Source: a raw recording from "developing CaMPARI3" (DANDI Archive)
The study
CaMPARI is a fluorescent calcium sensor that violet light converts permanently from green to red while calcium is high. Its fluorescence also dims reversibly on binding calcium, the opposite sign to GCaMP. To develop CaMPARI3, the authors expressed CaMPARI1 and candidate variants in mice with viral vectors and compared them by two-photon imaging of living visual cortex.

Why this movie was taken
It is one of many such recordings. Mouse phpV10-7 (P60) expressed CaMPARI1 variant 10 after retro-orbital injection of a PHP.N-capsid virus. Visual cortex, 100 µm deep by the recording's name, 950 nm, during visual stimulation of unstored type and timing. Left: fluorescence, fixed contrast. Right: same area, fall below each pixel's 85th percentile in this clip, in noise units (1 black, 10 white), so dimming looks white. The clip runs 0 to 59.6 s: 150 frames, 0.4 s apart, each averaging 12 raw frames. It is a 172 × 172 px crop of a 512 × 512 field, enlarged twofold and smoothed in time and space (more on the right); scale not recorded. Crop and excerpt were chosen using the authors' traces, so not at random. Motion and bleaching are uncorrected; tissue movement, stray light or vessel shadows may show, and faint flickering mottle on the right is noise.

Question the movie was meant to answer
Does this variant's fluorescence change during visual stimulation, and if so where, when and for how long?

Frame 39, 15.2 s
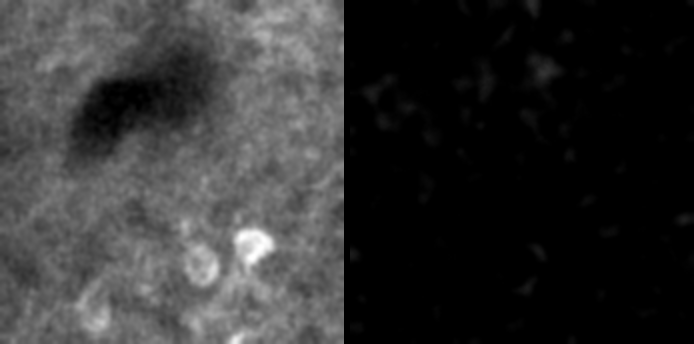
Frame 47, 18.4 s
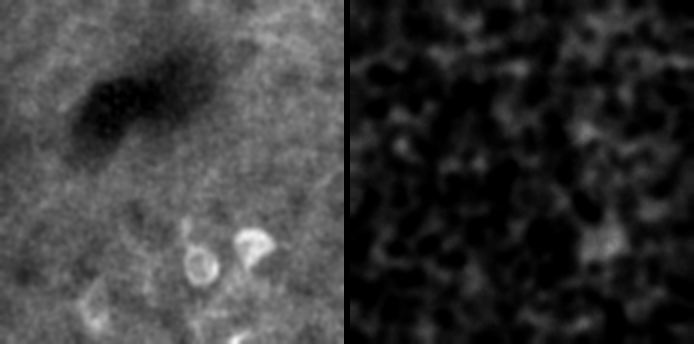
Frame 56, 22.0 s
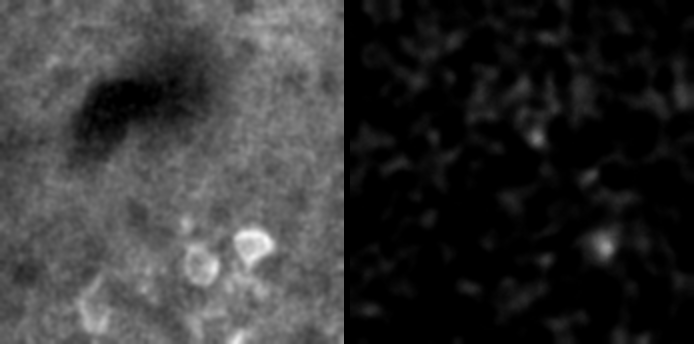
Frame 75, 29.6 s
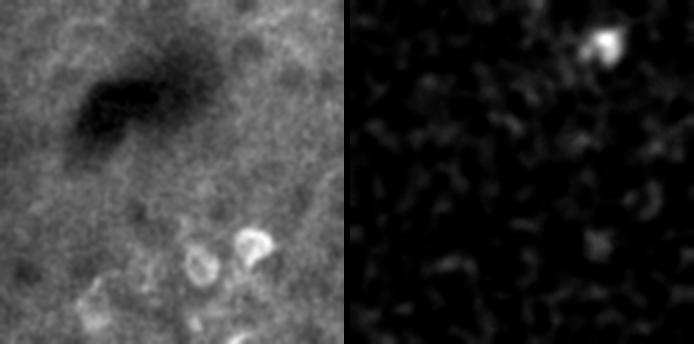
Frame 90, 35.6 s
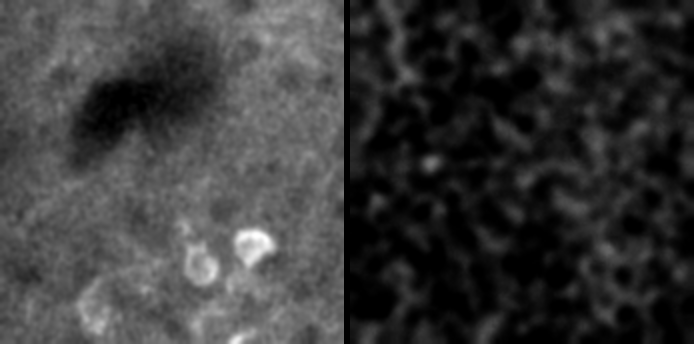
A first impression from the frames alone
One neuron dims for about 3 s while its labelled neighbour barely changes. Seen: the wedge-shaped soma dims from about 18.0 s, stays about 7 to 8% down until about 21 s, and recovers gradually by about 25 s. The neuropil recovers earlier and the ring-shaped neuron falls only 1 to 2.5%. The cell keeps its outline and position. Known: CaMPARI dims reversibly when calcium binds. Inference: this is the best candidate in the clip for spike-driven somatic calcium, because a common loss of light should have lowered the adjacent soma too. The slow tail could come from continued firing or from slow calcium release by this variant.

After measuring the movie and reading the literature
One neuron dims alone for several seconds
In the visual cortex of a living mouse, one neuron carrying a sensor that darkens when calcium rises lost about 6% of its light once for roughly 3.5 seconds while a labelled neighbour kept its overall brightness, probably an ordinary brief calcium response, although a small shift in depth could not be ruled out.

The dimming is real, but it is one event in one cell. The wedge-shaped neuron begins to darken at about 17.6-18 s, sits 5-6% low from 18.4 to 21.2 s, is half recovered at 22 s and back by about 24 s. Its core falls 7.8%, so the reader's 7-8% describes the core. Of four labelled cells, only this one dims clearly: the ring-shaped neighbour falls 0.7%, a third cell 0.9% and a cropped cell at the edge 2.2%. It is the deepest soma-sized fall in the field. Averaging and smoothing treat all cells alike and could not create it; choosing the excerpt for dips makes it look more striking.

What caused it is untested: there is no inert reference colour, depth stack or stimulus log. Simple loss of light is ruled out by the neighbour's steady total. Sideways movement is negligible and the soma's outline does not change. But a further check went against a clean reading. The image outside the wedge predicts part of its dimming, about half of this event with one component, well above shifted controls. Most of that comes from inside the ring neuron: at the event its upper-left rim brightens by about 6% while an interior spot falls about 2.5%. Either the neighbour was changing too, or the tissue tilted slightly in depth. I therefore put calcium in the wedge cell at about 60% and a depth shift at about 28%.

A visual cause is only a hint. The recording length fits forty 8-s trials of gratings and gray, as in a closely matching study, and three of three neurons in another movie dim with exactly that rhythm. On that clock this event starts where those cells start. Yet the wedge falls in only 1 of 7 usable trials, two of its five dips fit the phase, and the average effect is no larger than at other phases. An equal dip at 54.8 s is out of phase and coincides with a neuropil dip.

Similar soma dimming appears in four of five other movies; a dimming cell beside a quiet labelled neighbour appears in one.

None of this is new in kind. PMC9871923, which I opened, reports CaMPARI1 dimming in about one in eight visual cortex neurons during gratings at 950 nm, with median peak responses near 10%. What remains is that variant 10 may behave alike. That neighbouring neurons respond differently is established knowledge. The recovery tail cannot separate slow calcium release from continued firing. No CaMPARI3 paper was found. The stimulus log, repeats of the same direction and an inert red marker would settle it.

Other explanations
1. Small axial shift or tilt acting mainly on this soma (about 28%, raised after the added tests). For: neighbour's rim and interior change oppositely at the event; held-out texture predicts about half of the fall; ring/neuropil rises about 3% at onset; cell3 contrast rises to 1.056, about 2 SD above its later mean; texture change from before to during is at the 90th percentile of matched intervals (5.51; null 5.40, SD 0.10); one small spot brightens 343 to 363. Against: wedge area and centroid unchanged; no general loss of outside texture (correlation 0.936, median 0.936). Synthetic blur reduces ring contrast more than wedge contrast, but blur is not a true axial shift.
2. Global signal amplified in the brightest cell (about 7%). Wedge slope on neuropil is 1.65 in fractional terms, r 0.89; but neuropil explains little of this event.
3. Common light loss as whole cause (about 3%): the ring's total stays within 2%.
4. Noise, smoothing or excerpting (under 2%). Averaging of 12 frames and smoothing could set the apparent rise and lengthen the fall slightly; they act equally on all cells. Excerpting for dips inflates how striking it looks.

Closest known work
PMC9871923 (opened), the nearest: CaMPARI1 and CaMPARI2 in mouse V1, 950 nm, 512x512 px, 30 frames/s, gratings 4 s on with 4 or 8 s gray, 8 directions x 5. Fluorescence decreases during visual stimulation in some neurons (12.5% tuned for CaMPARI1), median peak response about -0.105. Its Figure 4A caption says example single-cell traces are shown; the figure could not be viewed. Same: sensor family, region, wavelength, sign, size, only some cells responding. Differs: unmutated CaMPARI1, local AAV injection, trial statistics. Left as new: only that variant 10 may do the same, in one event of one cell.
PMC6202339 (opened): CaMPARI2; single-cell fluorescence changes to gratings in mouse V1 (Fig. 4b caption) and slow calcium unbinding of CaMPARI1, relevant to the tail.
PMC10570384 (opened): CaMPARI snapshots in freely moving mice; mentions dynamic recording and PHP.N virus for CaMPARI2. No such event in the passages read.
PMC6079023 (abstract only): another inverse calcium indicator family, in fly neurons.

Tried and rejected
- Lateral movement: within about 0.1 raw px.
- Common light loss: rejected by the ring's steady total.
- General defocus: not supported. Axial tilt: tested indirectly and NOT rejected.
- Stimulus locking: not found here (R2 0.10; 1 of 7 trials), although the same fit finds it in other6 cells (R2 0.41-0.73) and other2 neuropil (0.73).
- Of the five wedge dips, troughs at 19.2 and 36.4 s fall in the inferred grating phase; 8.8, 38.8 and 54.8 s do not (2 of 5).
- Slow sensor release: continued firing and off-rate cannot be separated; half-recovery comes under 1 s after the plateau ends.
- Withdrawn from my first draft: a cell spacing in micrometres (scale is not recorded; the centres are about 24-28 raw px apart).

